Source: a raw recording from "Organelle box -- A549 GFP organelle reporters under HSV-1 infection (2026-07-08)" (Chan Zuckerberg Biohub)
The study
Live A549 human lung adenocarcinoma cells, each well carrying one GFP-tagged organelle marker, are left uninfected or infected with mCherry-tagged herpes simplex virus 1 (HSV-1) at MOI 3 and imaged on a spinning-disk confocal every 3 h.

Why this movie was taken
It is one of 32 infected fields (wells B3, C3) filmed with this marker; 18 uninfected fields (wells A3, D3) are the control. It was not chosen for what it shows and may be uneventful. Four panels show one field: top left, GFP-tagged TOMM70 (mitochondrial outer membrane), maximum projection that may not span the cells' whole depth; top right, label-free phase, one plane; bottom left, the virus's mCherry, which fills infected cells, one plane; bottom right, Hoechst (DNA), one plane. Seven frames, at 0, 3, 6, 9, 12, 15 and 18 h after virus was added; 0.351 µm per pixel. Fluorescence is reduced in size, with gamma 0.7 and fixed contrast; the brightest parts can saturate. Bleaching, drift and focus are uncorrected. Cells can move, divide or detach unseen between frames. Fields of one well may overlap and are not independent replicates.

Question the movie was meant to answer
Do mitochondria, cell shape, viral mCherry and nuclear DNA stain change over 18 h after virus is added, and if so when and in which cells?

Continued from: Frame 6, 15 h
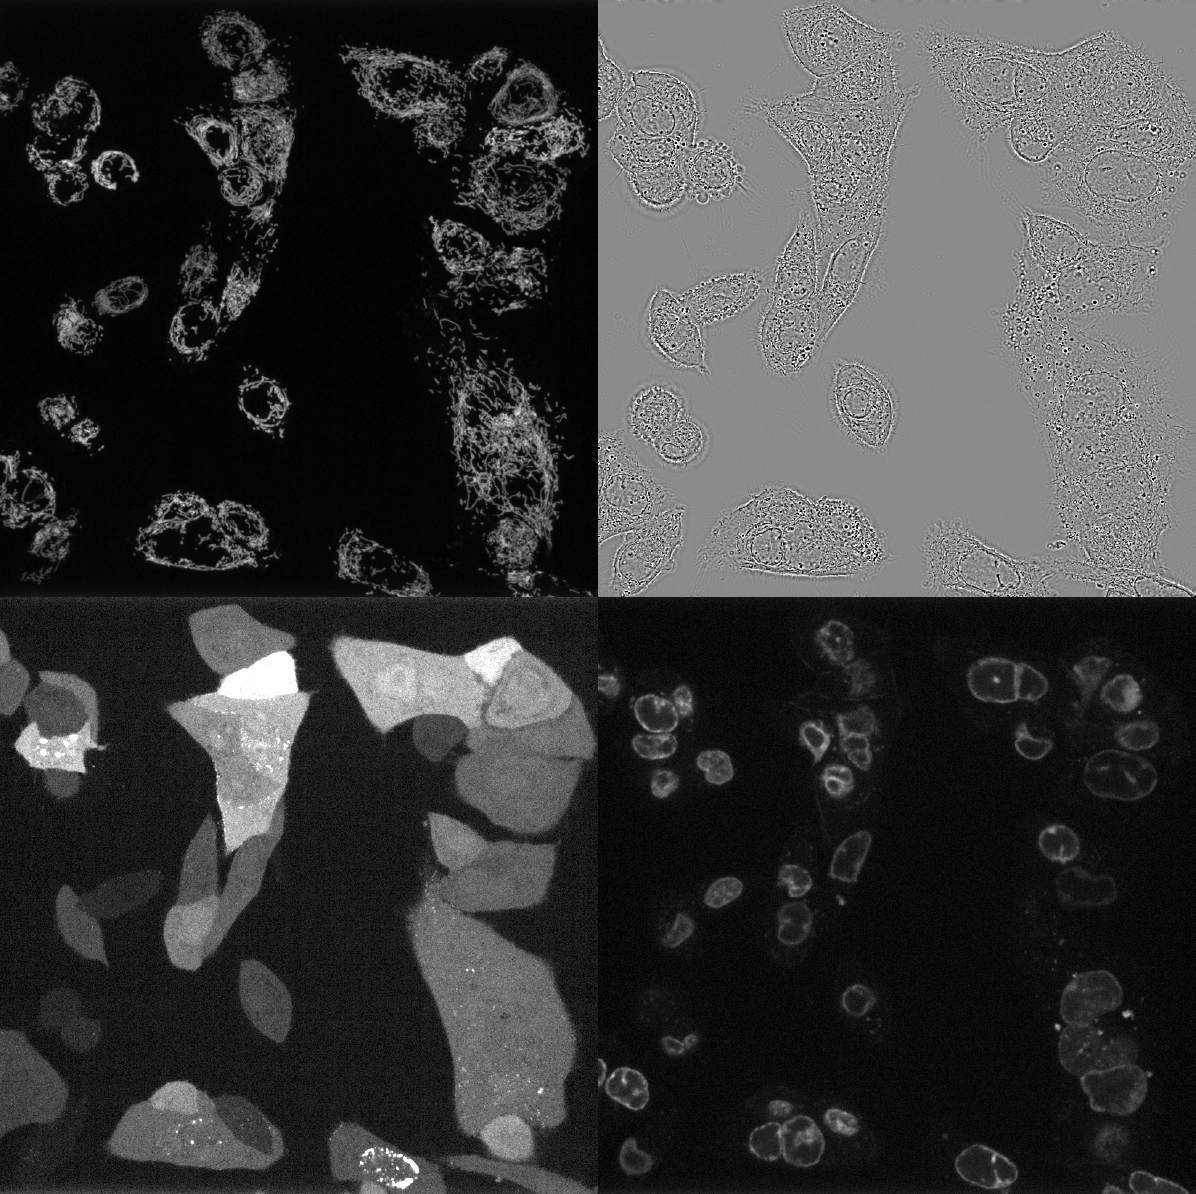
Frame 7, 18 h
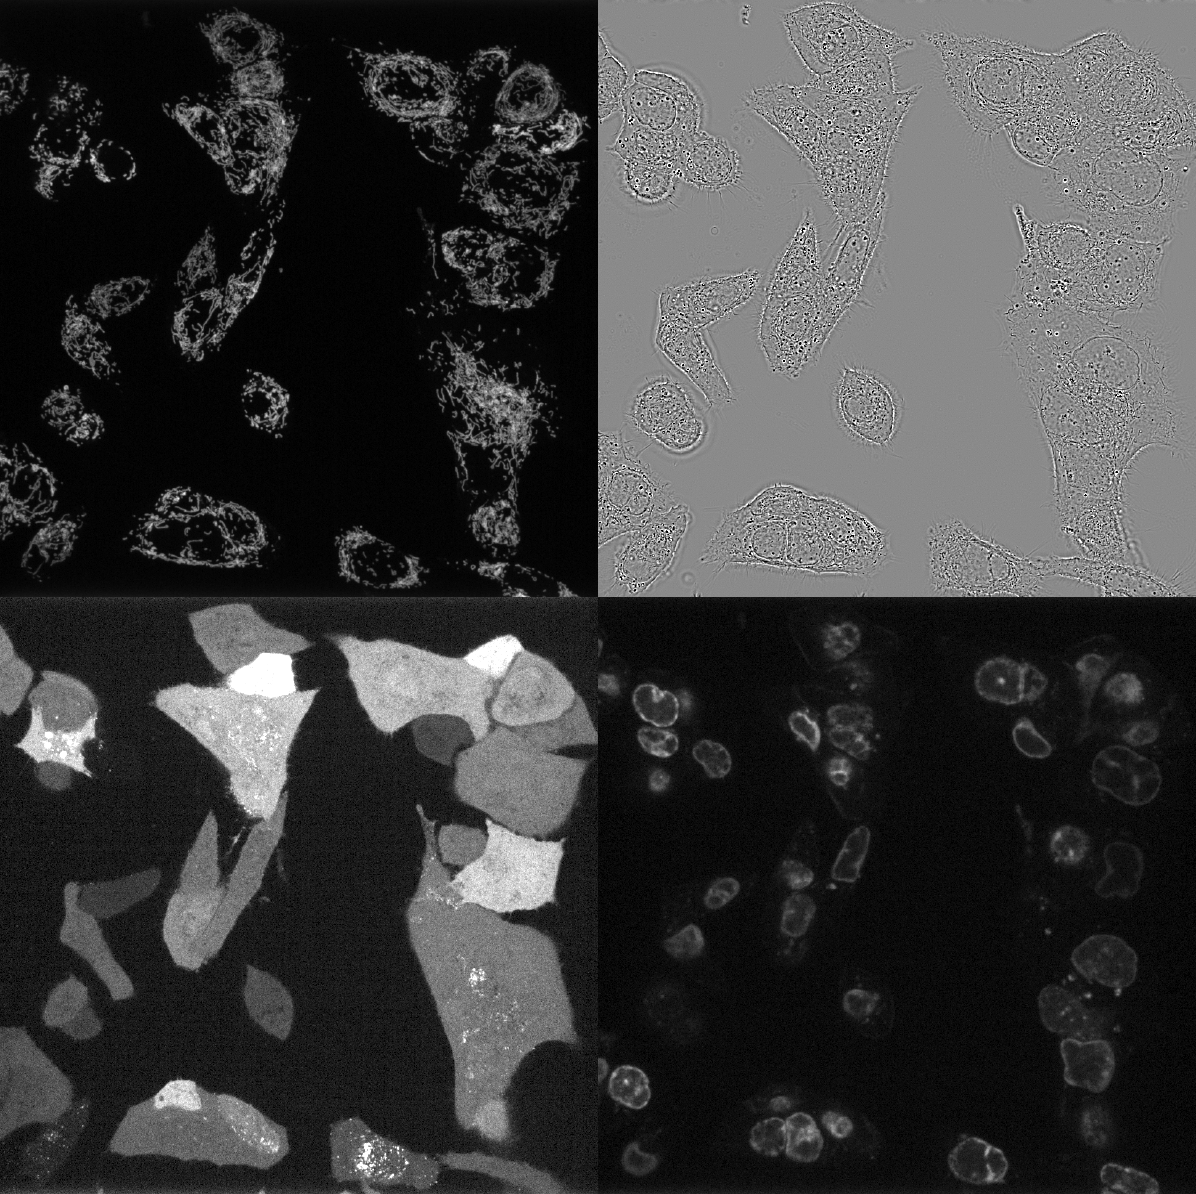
Infection is now reshaping cells, nuclei and mitochondria, and some boundaries between neighbours are gone. In the central island, the unequal mCherry territories have evened to within about a tenth of their mean across one triangular area, and TOMM70 threads that ringed separate nuclei now spread around the cluster. This favours fusion, though similar rises in expression could mimic it.

Fusion is not universal. The lower-edge island still holds separate cells: its dim right-hand member has nearly tripled and now outshines the large one, keeping its outline and filling with puncta, while the small bright cell stays distinct. In the right-hand pair, the cell that was the dimmer one at 15 h has more than tripled and overtaken its early-starting, shrinking neighbour across a crisp border. The large right-hand area scoops in its edge, draws mitochondria inward and gains mCherry puncta, suggesting weakened adhesion and vesicle accumulation.

More of the TOMM70 signal now lies in short pieces, probably late infection stress. The change is not confined to strong expressors: the contracted upper left cell, at most faintly positive, breaks its solid mitochondrial ring into dots. Cells still retain mCherry, so widespread lysis has not occurred by 18 h.

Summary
These A549 cells began as flat islands with threadlike mitochondria and smooth nuclei. Two mitotic cells had apparently left mitosis by 3 h, and an mCherry-negative cell probably divided between 6 and 9 h beside expressing neighbours. HSV-1 expresses its genes in the host nucleus, so a reporter appears only after entry, transcription, translation and fluorophore maturation. Reporter expression was first visible at 6 h in a few cells, rose steeply by 9 h, reached most of the field by 12 h and nearly all of it by 15 h. Neighbours differed greatly, probably in viral dose, timing or cell state, with secondary spread possible later.

As mCherry rose, many nuclei lost interior Hoechst and kept a rim, clearest from 9 h, as expected if viral replication compartments push chromatin outward (PMC5378911). Left-hand cells narrowed or rounded by 9 h, although one later re-spread. Mitochondria moved around nuclei and some networks fragmented, but threads persisted in many cells. From 9 h some neighbours apparently merged, yet most cells remained attached and retained mCherry.

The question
Largely yes. Viral mCherry is absent at 0 and 3 h, in a minority at 6 h and nearly field-wide by 15 h; two uninfected fields show none. Nuclear Hoechst changes from interior texture to rims in many reporter-positive cells from 9 h, whereas uninfected nuclei keep their texture to 18 h, so this change can be tied to infection. Overall Hoechst dimming cannot be: uninfected nuclei also dim, though less. Cells shorten, narrow or round from 6–9 h, mCherry-negative ones included, while uninfected cells go on spreading and dividing. Mitochondria respond unevenly: one-sided clusters in two large cells tighten by 6 h, one of these fragments at 9 h, perinuclear rings appear at 12–15 h, and the brightest early cell still had threads at 9 h. The share of TOMM70 signal in short pieces rises from about 9% to 17% by 18 h, and similarly in two other infected fields, but hardly changes in the uninfected ones. Late shortening is therefore probably infection-linked, but perinuclear rings and one-sided clusters also occur without virus.

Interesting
Infected neighbours may fuse. By 9 h a cell that was mCherry-negative at 6 h shared one even mCherry level with a neighbour it had been separated from, and by 12 h one mitochondrial ring enclosed both nuclei. The large right-hand area has even mCherry across several nuclei from 12 h, and the central island evens out by 18 h. Fusion is rare in most HSV-1 infections, although known viral mutations cause it (PMC5962101). I am moderately confident: overlap could mimic it, the lower-edge cells stay separate, and the right-hand pair at 18 h appears to share a mitochondrial ring despite a crisp mCherry border. Membrane labelling, mixing differently labelled cells, or photobleaching mCherry on one side would test continuity.

The right-hand cell's mitochondria broke into dots at 9 h, before its mCherry was visible, and threads occupied the territory at 15 h. This could be reversible fission during early infection, or mitochondria arriving by fusion. Confidence is low, because cell identities there were lost between 9 and 12 h; faster imaging with photoactivatable mitochondria and an immediate-early reporter would distinguish them.

mCherry puncta appeared at 9 h in two cells with weak diffuse signal, then multiplied near nuclei in several cells. They could be degradative vesicles, ingested infected-cell material or viral assemblies. Confidence in their identity is low; LAMP1 and capsid co-labelling, with uptake or autophagy inhibitors, would test this.

